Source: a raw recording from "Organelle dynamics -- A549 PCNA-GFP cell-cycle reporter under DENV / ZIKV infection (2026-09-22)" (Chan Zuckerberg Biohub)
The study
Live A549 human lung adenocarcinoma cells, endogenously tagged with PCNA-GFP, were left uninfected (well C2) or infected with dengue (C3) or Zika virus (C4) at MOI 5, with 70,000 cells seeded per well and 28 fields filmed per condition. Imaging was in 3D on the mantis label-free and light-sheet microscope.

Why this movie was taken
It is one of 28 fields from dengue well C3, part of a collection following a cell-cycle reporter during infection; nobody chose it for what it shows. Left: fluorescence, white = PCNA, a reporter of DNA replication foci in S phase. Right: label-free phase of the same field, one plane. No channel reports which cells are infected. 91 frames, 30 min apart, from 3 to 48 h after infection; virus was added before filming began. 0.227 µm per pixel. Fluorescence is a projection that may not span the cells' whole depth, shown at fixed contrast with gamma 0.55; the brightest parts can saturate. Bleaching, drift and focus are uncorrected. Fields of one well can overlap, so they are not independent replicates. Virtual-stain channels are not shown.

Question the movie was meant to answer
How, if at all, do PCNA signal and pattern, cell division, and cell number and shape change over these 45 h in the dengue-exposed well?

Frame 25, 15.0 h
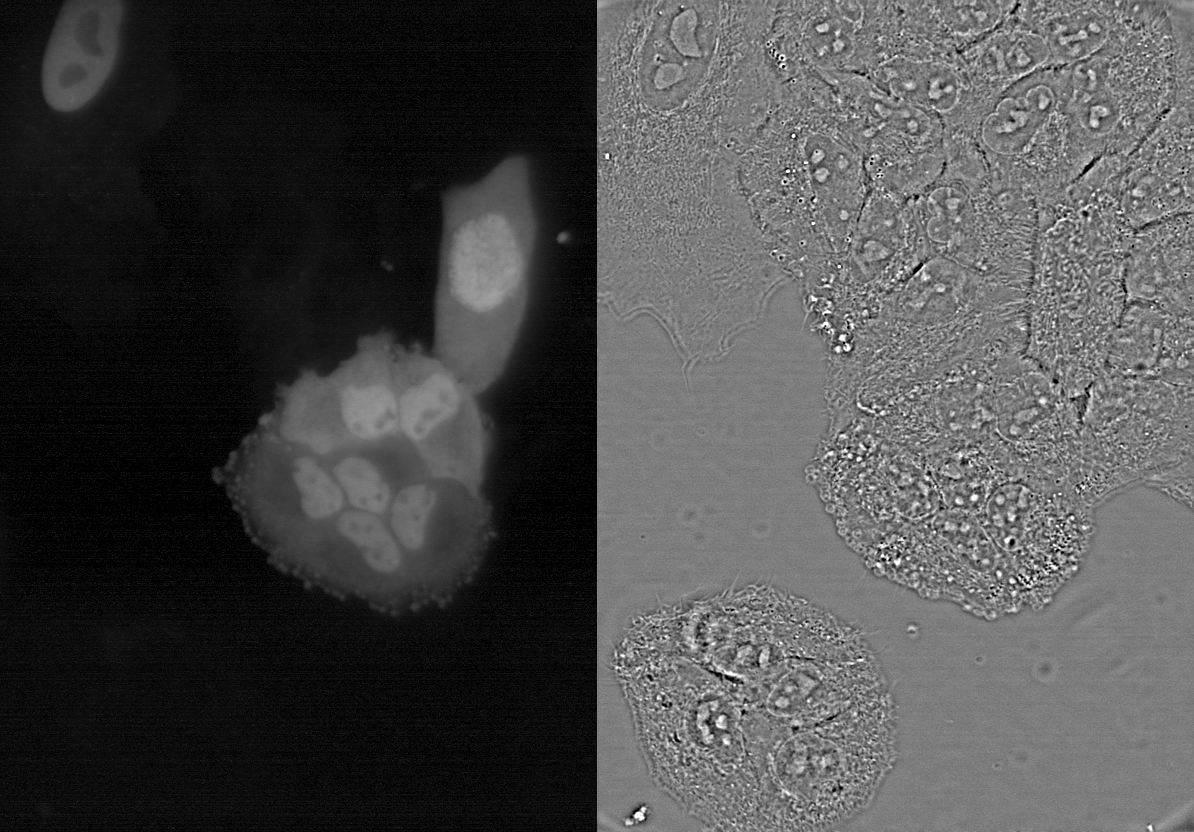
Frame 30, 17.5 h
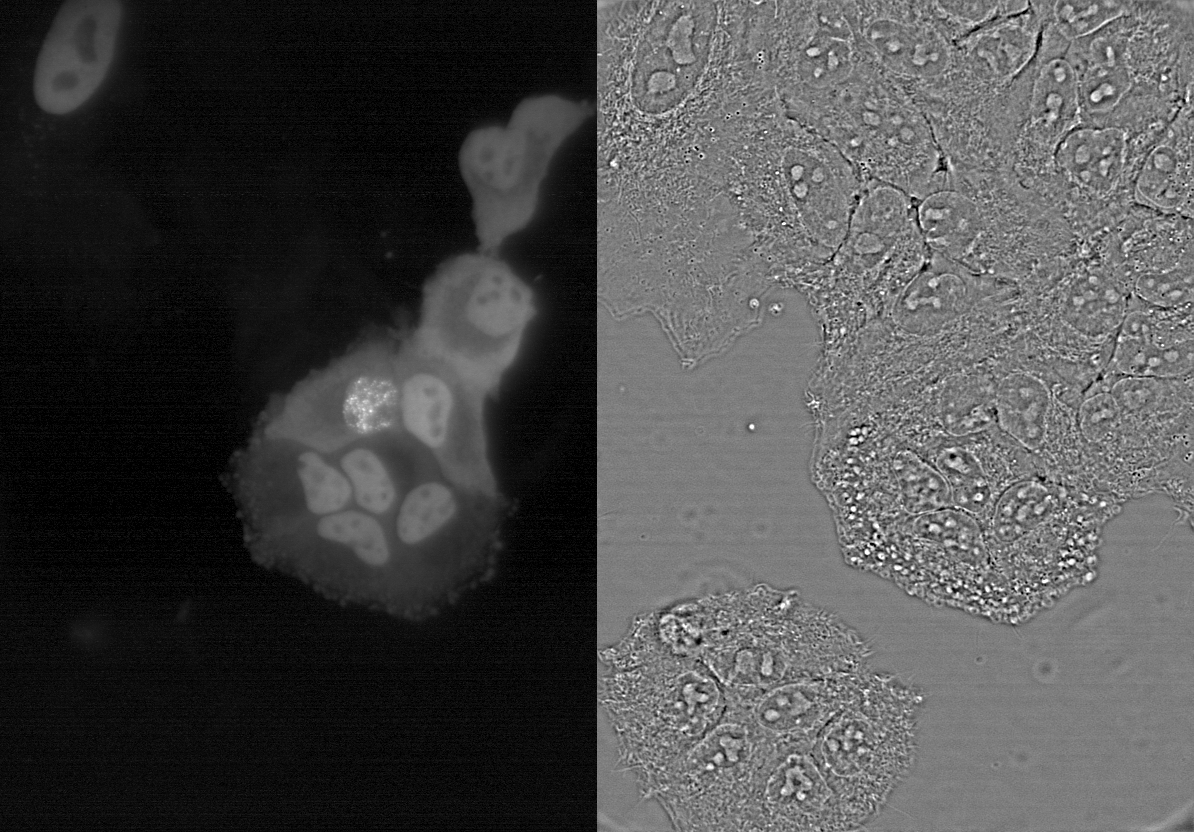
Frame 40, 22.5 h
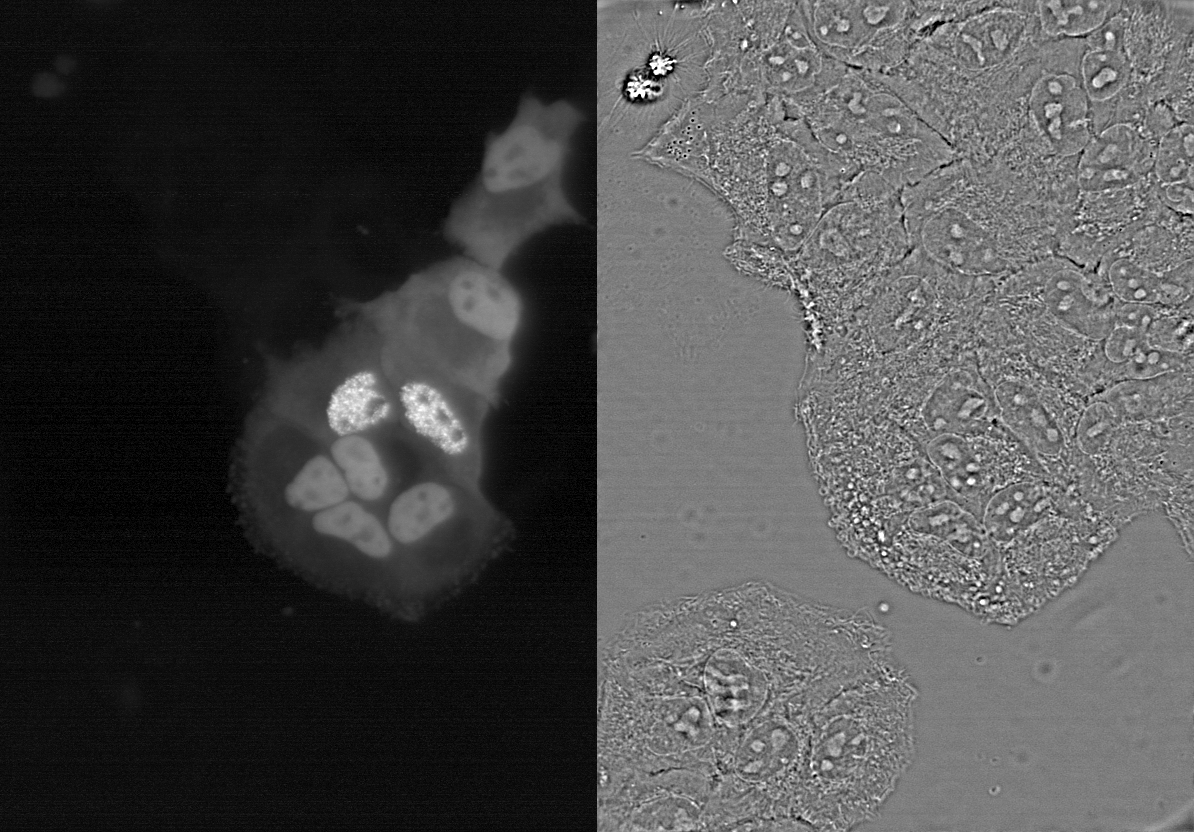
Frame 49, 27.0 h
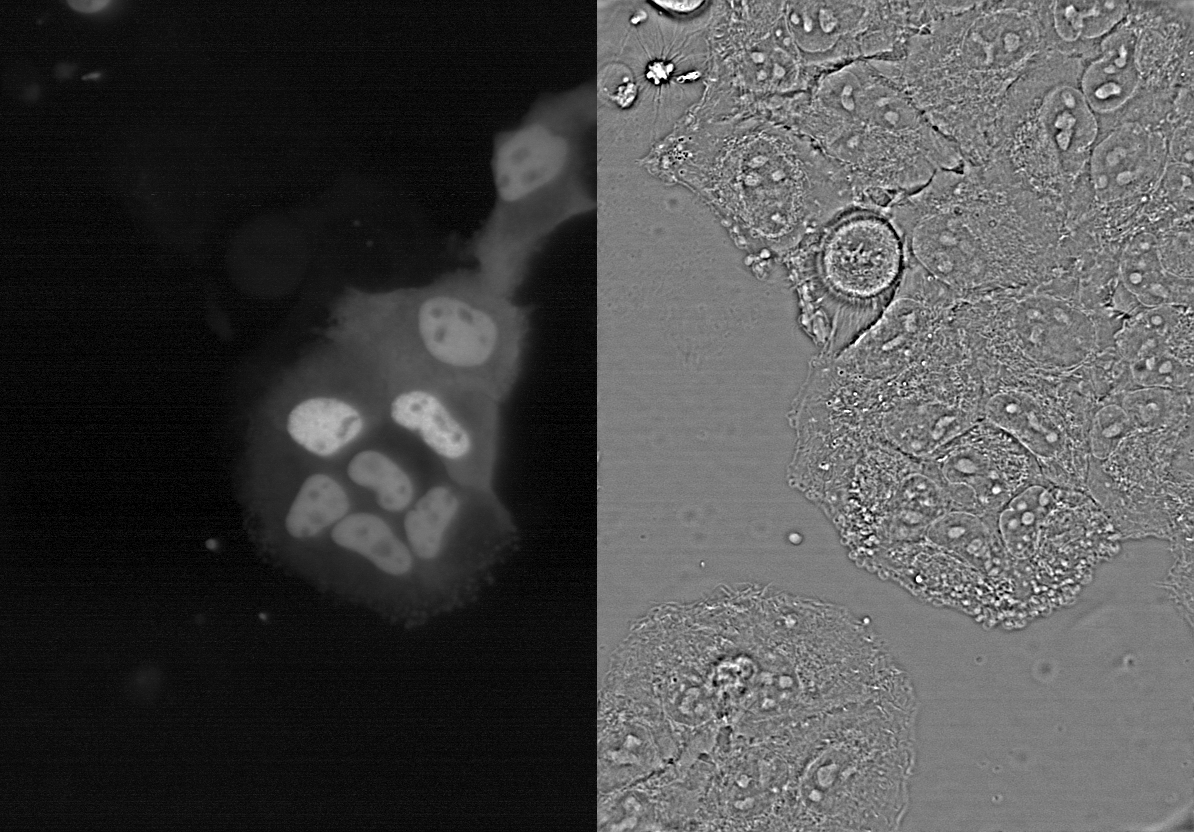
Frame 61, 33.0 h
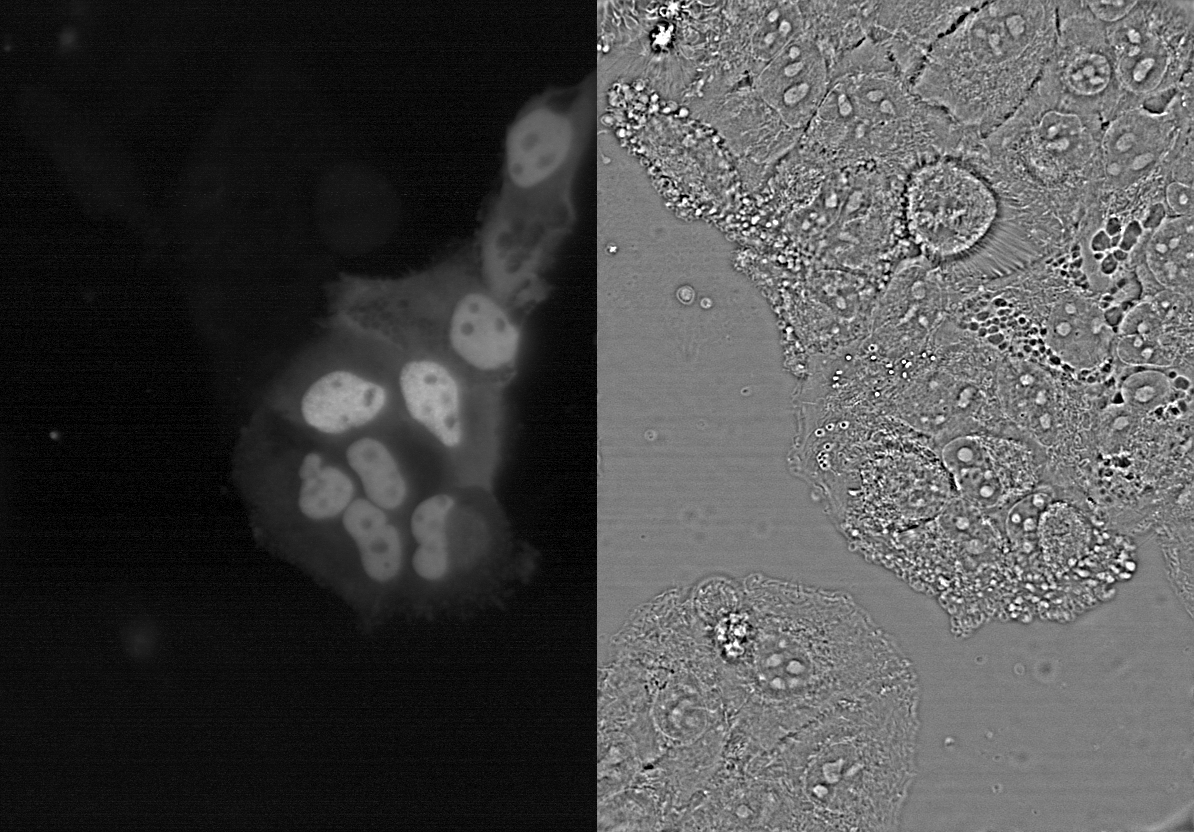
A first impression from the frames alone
Sister nuclei out of step in S phase lose their replication foci together. Seen: one sister gains speckled PCNA at 17-17.5 h and the other at 19-20 h. Both are densely speckled at 22.5 h and almost smooth by 23.5-24.5 h, and neither passes through the coarse late-S clumps their mother showed. Nucleoli and neighbouring nuclei stay sharp, so defocus is unlikely. Inference: two independent S phases should end 2-3 h apart, so simultaneous loss after about 6 and 4 h suggests a shared trigger that stopped forks or unloaded clamps, such as a checkpoint, nucleotide shortage, light damage, or a signal passed through a persisting bridge between the sisters. The nuclear signal stays high, as expected if clamps are released into the nucleoplasm rather than degraded.

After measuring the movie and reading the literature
Two virus-exposed sister cells abandon DNA copying together
In one field of a dengue-exposed well, two sister cells that began copying their DNA 2.5 hours apart both lost their replication spots within the same hour, long before copying should have finished, and neither was seen to divide in the following day; whether the virus caused it is untested.

The tests that would settle cause could not be run: there is no marker of DNA synthesis or infection, no raw stack, and one well per condition. What follows concerns one sister pair.

A cell copying its DNA gathers PCNA into foci that pass from fine speckles to coarse late clumps, then vanish before mitosis. In a dengue-exposed field, two sisters left this programme early. The left gained foci at 17.5 h, the right at 20.0 h; both lost them between 23 and 24 h, falling to 0.71 and 0.74 of the previous value in the first half-hour. Neither formed late clumps, although their mother and neighbours did. Their S phases lasted about 6 and 3.5-5 h, against 12.5-15.5 h in ten uninfected tracks from at least seven nuclei. Nuclear PCNA was retained, and no division followed by 48 h. Premature exit is the best reading of these two nuclei.

Several measurements temper it. Contrast had been falling for hours, so the shared step ends a decline. Nuclear area rose at the same step, and a neighbouring cell drew away just then. The images are a projection that may not span the nucleus, so foci could in principle have left the imaged depth; edges, nucleoli and integrated signal argue against this, though some later edge values approach those of the blurred control. Excerpting is not at issue, since consecutive frames were examined.

Other movies give partial support. Five further exposed nuclei, in three of three other exposed fields, lose foci without clumps, but one had a normal 13.5 h S phase, one later regained weak speckles, one stayed slightly granular and condensed, and two faded before death. Other exposed nuclei finished S normally. In two uninfected fields, seven of seven inspected exits passed through clumps. A link to virus exposure is possible, not established.

The shared trigger is weaker still. No other pair showed it in five movies. One staggered uninfected pair exited about 6 h apart. Chance or inherited infection timing would suffice. A well-wide event remains possible: one nucleus in field 0147 lost foci at the same frame and regained them an hour later, while another there did not change. A bridge is unlikely given the staggered entry.

The nearest opened work shows hydroxyurea dissolving PCNA foci reversibly; dengue represses host translation in this time window. Joining these is inference. The record has no paper, and my searches found no report of mid-S loss of PCNA foci in flavivirus infection. Scoring all fields, with EdU and viral antigen, would decide.

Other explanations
1. Two independent losses coinciding by chance. For: other exposed nuclei fade at various times; both sisters were already declining. About 0.35 for the synchrony.
2. Inherited common infection timing. For: same mother, same exposure. Against: infection not seen; one Zika pair of adjacent nuclei (lineage unverified) ended differently, one finishing S and dividing while the other faded and died. About 0.3.
3. Well-wide event at 23-23.5 h. For: a C3_0147 nucleus falls 0.355 to 0.111 at the same frames 41-42 and recovers at 44. Against: another there is unchanged (0.242 to 0.235), uninfected ratios are 0.93-1.17. About 0.15.
4. Local disturbance. For: dark clefts open around the cell beside the sisters at frames 41-44, and both nuclear areas rise at 41-42. Against: the clefts close by about frame 50 but the foci do not return. About 0.1.
5. Signal through a bridge. Against: S entry 2.5 h apart, a boundary between the cells, no bridge seen. Below 0.05.
6. Light damage. Against: uninfected cells on the same schedule finish S and divide. Sensitised infected cells are not excluded. About 0.05.
7. Defocus or foci leaving the projected depth. Against: edges, nucleoli and integrated signal kept, smooth for a day. About 0.07.
8. Fast normal S. Against: duration, missing clumps, no mitosis. About 0.05.
Rivals 6-8 concern the loss itself; 1-5 concern its timing.

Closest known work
Nearest, opened (passages): PMC11765805. Hydroxyurea rapidly dissolves PCNA foci in living cells; washout restores them. Same: PCNA leaves replication sites mid-S. Differs: drug-induced, reversible, no virus, no sister timing. What is left as new: the same kind of loss without added drug, in a virus-exposed well, without return or division, in two staggered sisters together.
Opened (passages): PMC5225315. Dengue represses host translation, measurable at 18 h and strong by 36 h in Huh7, with similar repression in A549. Same: a possible cause in the right window. Differs: passages read do not address DNA replication.
Abstract only: PMC10653888, eIF2alpha phosphorylation peaks at 24 h in dengue and Zika infection; no S-phase readout. PMC9093132, Zika mitotic catastrophe with DNA damage in neural progenitors; different outcome. PMC9937006, coronavirus S-phase arrest; other virus. PMC3447815, PCNA patterns define early, mid and late S.

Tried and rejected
The first two segmentations merged or clipped nuclei before frame 40; their pre-40 areas and integrals are not used. The two G1 control nuclei also merged or drifted in a check, so their values carry no weight and the focus control rests on the sisters' own edges. The index alone cannot identify premature exit: control tracks C2_0046 25, 41, 44 and 50 look flat or falling but show clumps by eye. C3_0147 track 39 is a dying cell. C3_0147 track 45 recovers from its dip and later shows clumps. The two 11-11.5 h tracks in C3_0147 are, by position, one nucleus. Zika track 31 (3.0 h) was not inspected and is not counted. Near-simultaneous exit also occurs normally: two adjacent lower nuclei in the main movie exit at frames 15 and 16. Searches on sister synchrony, EdU with flavivirus and histone supply gave no direct match.

